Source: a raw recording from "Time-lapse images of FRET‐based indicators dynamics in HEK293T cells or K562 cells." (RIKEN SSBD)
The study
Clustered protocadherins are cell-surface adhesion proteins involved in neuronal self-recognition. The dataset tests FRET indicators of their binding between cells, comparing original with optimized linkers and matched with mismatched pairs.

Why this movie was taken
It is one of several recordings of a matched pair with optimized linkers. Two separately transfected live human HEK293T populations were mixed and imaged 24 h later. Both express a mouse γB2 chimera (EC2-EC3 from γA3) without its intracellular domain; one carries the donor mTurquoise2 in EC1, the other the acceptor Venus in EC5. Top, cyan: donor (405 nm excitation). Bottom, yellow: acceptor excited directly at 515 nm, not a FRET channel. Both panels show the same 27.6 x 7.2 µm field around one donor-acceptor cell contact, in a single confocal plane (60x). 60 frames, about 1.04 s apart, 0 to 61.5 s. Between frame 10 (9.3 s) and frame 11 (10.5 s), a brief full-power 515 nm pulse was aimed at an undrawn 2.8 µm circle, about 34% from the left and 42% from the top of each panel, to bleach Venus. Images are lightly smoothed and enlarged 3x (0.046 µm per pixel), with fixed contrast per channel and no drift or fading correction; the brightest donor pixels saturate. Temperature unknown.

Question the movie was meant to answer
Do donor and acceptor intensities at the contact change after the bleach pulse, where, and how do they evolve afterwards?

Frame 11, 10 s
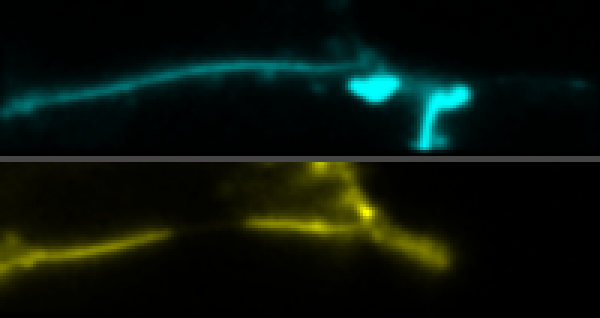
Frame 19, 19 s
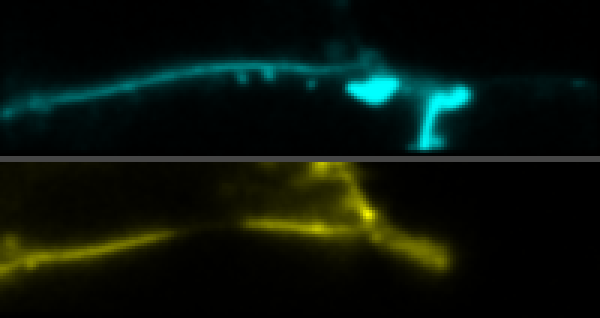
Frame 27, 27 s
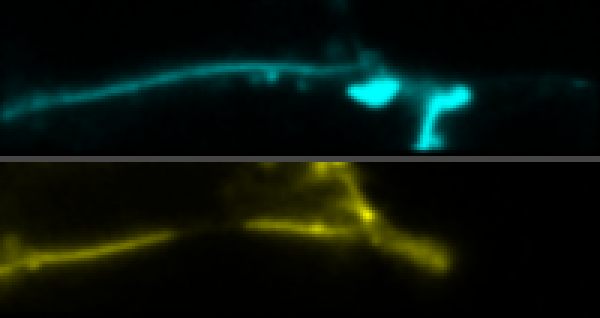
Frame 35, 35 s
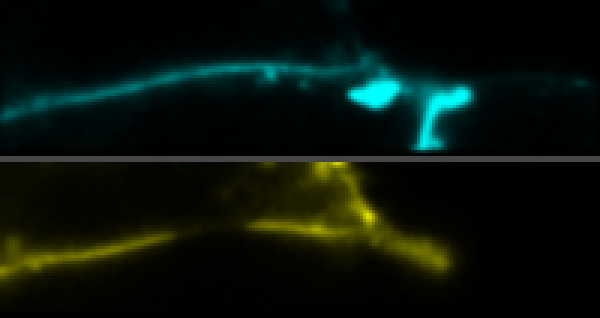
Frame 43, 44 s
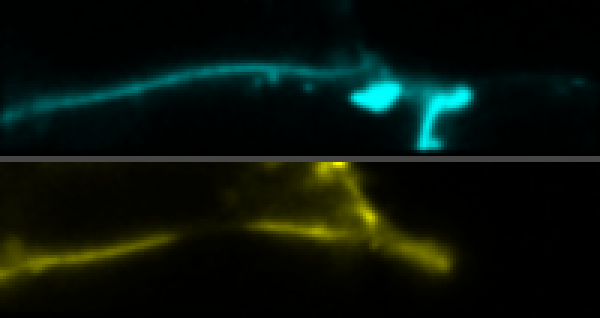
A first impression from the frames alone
Acceptor stays locked for 51 s although the chimera has no intracellular domain. Seen: the Venus gap appears in one frame and stays about 3.6 µm wide with a dark middle to the end, without clear edge broadening. Known: γB4 without its intracellular domain forms ordered arrays between HEK293 cells (PMC11830823). Inference: extracellular trans pairing, perhaps with cis assembly, is enough to hold most acceptors. The background does not state that the contact is this static. Confidence is high for slow exchange and moderate for the cause, because this recording has no unbound surface membrane bleached for comparison.

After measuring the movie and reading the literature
Tailless protocadherin stays put at cell contacts
After a short stretch of a cell-cell contact was bleached, most of an adhesion protein lacking its inner tail failed to move back in for about 50 seconds, and a bleached gap also persisted in one clear contact between mismatched partners, so what holds the protein still remains untested.

The cause could not be tested: no free membrane was bleached, there are no interface mutants, and only one clear mismatched contact was available. What follows separates the stillness from its explanation.

Seen: when Venus is bleached in this contact, the gap stays. Corrected for fading, about 5% of the lost signal returns by 62 s. The gap is 3.9 µm wide at both ends of the record, and apparent D from its edges is at most about 0.0013 µm²/s. The whole profile fits D of 0.0006, or about 5% mobile with the rest fixed; 16 of 18 implanted cases were recovered. Intracellular Venus visibly refills in three other movies; in the main one it does so only after fading correction.

The gap persists in 4 of 4 matched contacts including this one, with 2-12% of lost signal returning. None of these proteins has an intracellular domain, so the first half of the inference stands: its own tail is not needed. The lock is not shown to be complete. The donor brightening declines in 3 of 4 matched movies, and other4 allows a 20% mobile pool.

The second half, that trans pairing holds the acceptor, is untested. In one clear mismatched contact the donor barely brightens (1.075 against 1.031), yet Venus stays at 16-18 of 82 units where D of 0.01 predicts about 22. This suggests that pairing with the labelled partner is not required for a persistent gap. However, 13-15% of lost signal returns there, more than in 3 of 4 matched contacts, and a substantial mobile pool fits only moderately worse. It is not shown to be equally still. The second mismatched movie also keeps its gap, but its contact is unclear.

Could the data handling produce it? Smoothing (0.8 raw pixel) sets the sharpest measurable edge but cannot keep a 3.9 µm gap dark. Fixed contrast and acceptor saturation cannot either. A single plane leaves haze and vertical motion as errors of several percent, as large as the recovery measured.

The nearest paper is the source, PMC8593154 (opened): its Fig. 2d caption says Venus was plotted over time, but the text read draws no mobility conclusion. Tailless γB4 forms ordered arrays (PMC11830823); tailless E-cadherin is more mobile (PMC4728362), and LI-cadherin moves at 0.124 µm²/s in HEK293 contacts (PMC3478510). No FRAP study of clustered protocadherins appeared in eight searches; that does not exclude one.

Verdict: slow acceptor exchange confirmed in four matched contacts; cause open between cis assembly or confinement and trans pairing.

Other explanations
1. Matched trans pairing, with or without cis zipper, holds the acceptor (first reader). For: FRET in 4 of 4 matched contacts; ordered zigzag arrays of γB4 without its intracellular domain in HEK293 cells (PMC11830823); slightly larger return in mismatched than in 3 of 4 matched movies. Against: the gap persists in the one clear mismatched contact. About 0.35 as main cause.

2. Generally slow membrane diffusion (stage temperature, corrals) or a depleted reservoir. For: no free-membrane bleach, temperature unknown. Against: LI-cadherin moves at 0.124 µm²/s in HEK293 contacts and 0.42 outside (PMC3478510), though in another laboratory at 37 °C. About 0.15.

3. Artefact of fading, drift, saturation or display. Measured and too small to hide fast exchange. About 0.03.

4. Weak Venus dimerisation, its place in EC5, or unlabelled or endogenous partners. Not tested. About 0.07.

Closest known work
Nearest: PMC8593154 (opened), the source paper; same experiment, Venus plotted over time for γB2, no mobility conclusion in the text read. What is left as new: measured limits on Venus exchange, and the persistent gap in one clear mismatched contact.
PMC11830823 (opened passages): γB4 without its intracellular domain forms ordered arrays at HEK293 contacts; another isoform, static EM, no FRAP passage found by keyword.
PMC4728362 (opened passages): E-cadherin FRAP; deleting tail, trans or cis each lowers the immobile fraction to about the 31% of a non-binding mutant. Same kind of test, different outcome.
PMC3478510 (opened passages): LI-cadherin FRAP in HEK293 contacts, 0.124 µm²/s; quotes up to 90% immobile E-cadherin in mature plaques.
PMC3847041 (opened passages): N-cadherin acceptor-bleach FRET with cis and trans mutants.
PMC10544333, PMC4660814 (opened by keyword): protocadherin trafficking, no FRAP passage found.
PMC7505656 (not opened, abstract only): E-cadherin ectodomain cis clustering.

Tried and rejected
First implant test: its added noise kept static structure and its edge window was too narrow for fast diffusion; discarded and rebuilt. One edge fit failed in its first bin (other3 right).
Other7's default trace met bright organelles; redone on the donor ridge. Its unbleached stretch also fell from 80.9 to 64.7 around the pulse, which weakens its fading correction.
Other8 not used as strong evidence: patchy donor, Venus clusters perhaps intracellular.
Other4's best one-pool D is 0.005 and its best two-pool fit is 20% mobile, against an edge D of 0.0000; ER beneath the seam recovers and may explain it, but this was not separated. Other6's left edge sharpens (D -0.0007, CI excludes 0), so motion or focus also affects edges.
Donor brightening relative to far seam declines in main (1.23 to 1.18), other6 (1.26 to 1.15) and other4 (1.15 to 1.02), but not in other3 (1.19 to 1.20). Some exchange, uneven donor fading or movement could cause this; it counts mildly against a complete lock.
A haze-subtracted comparison of all movies was not run because the call limit was near.

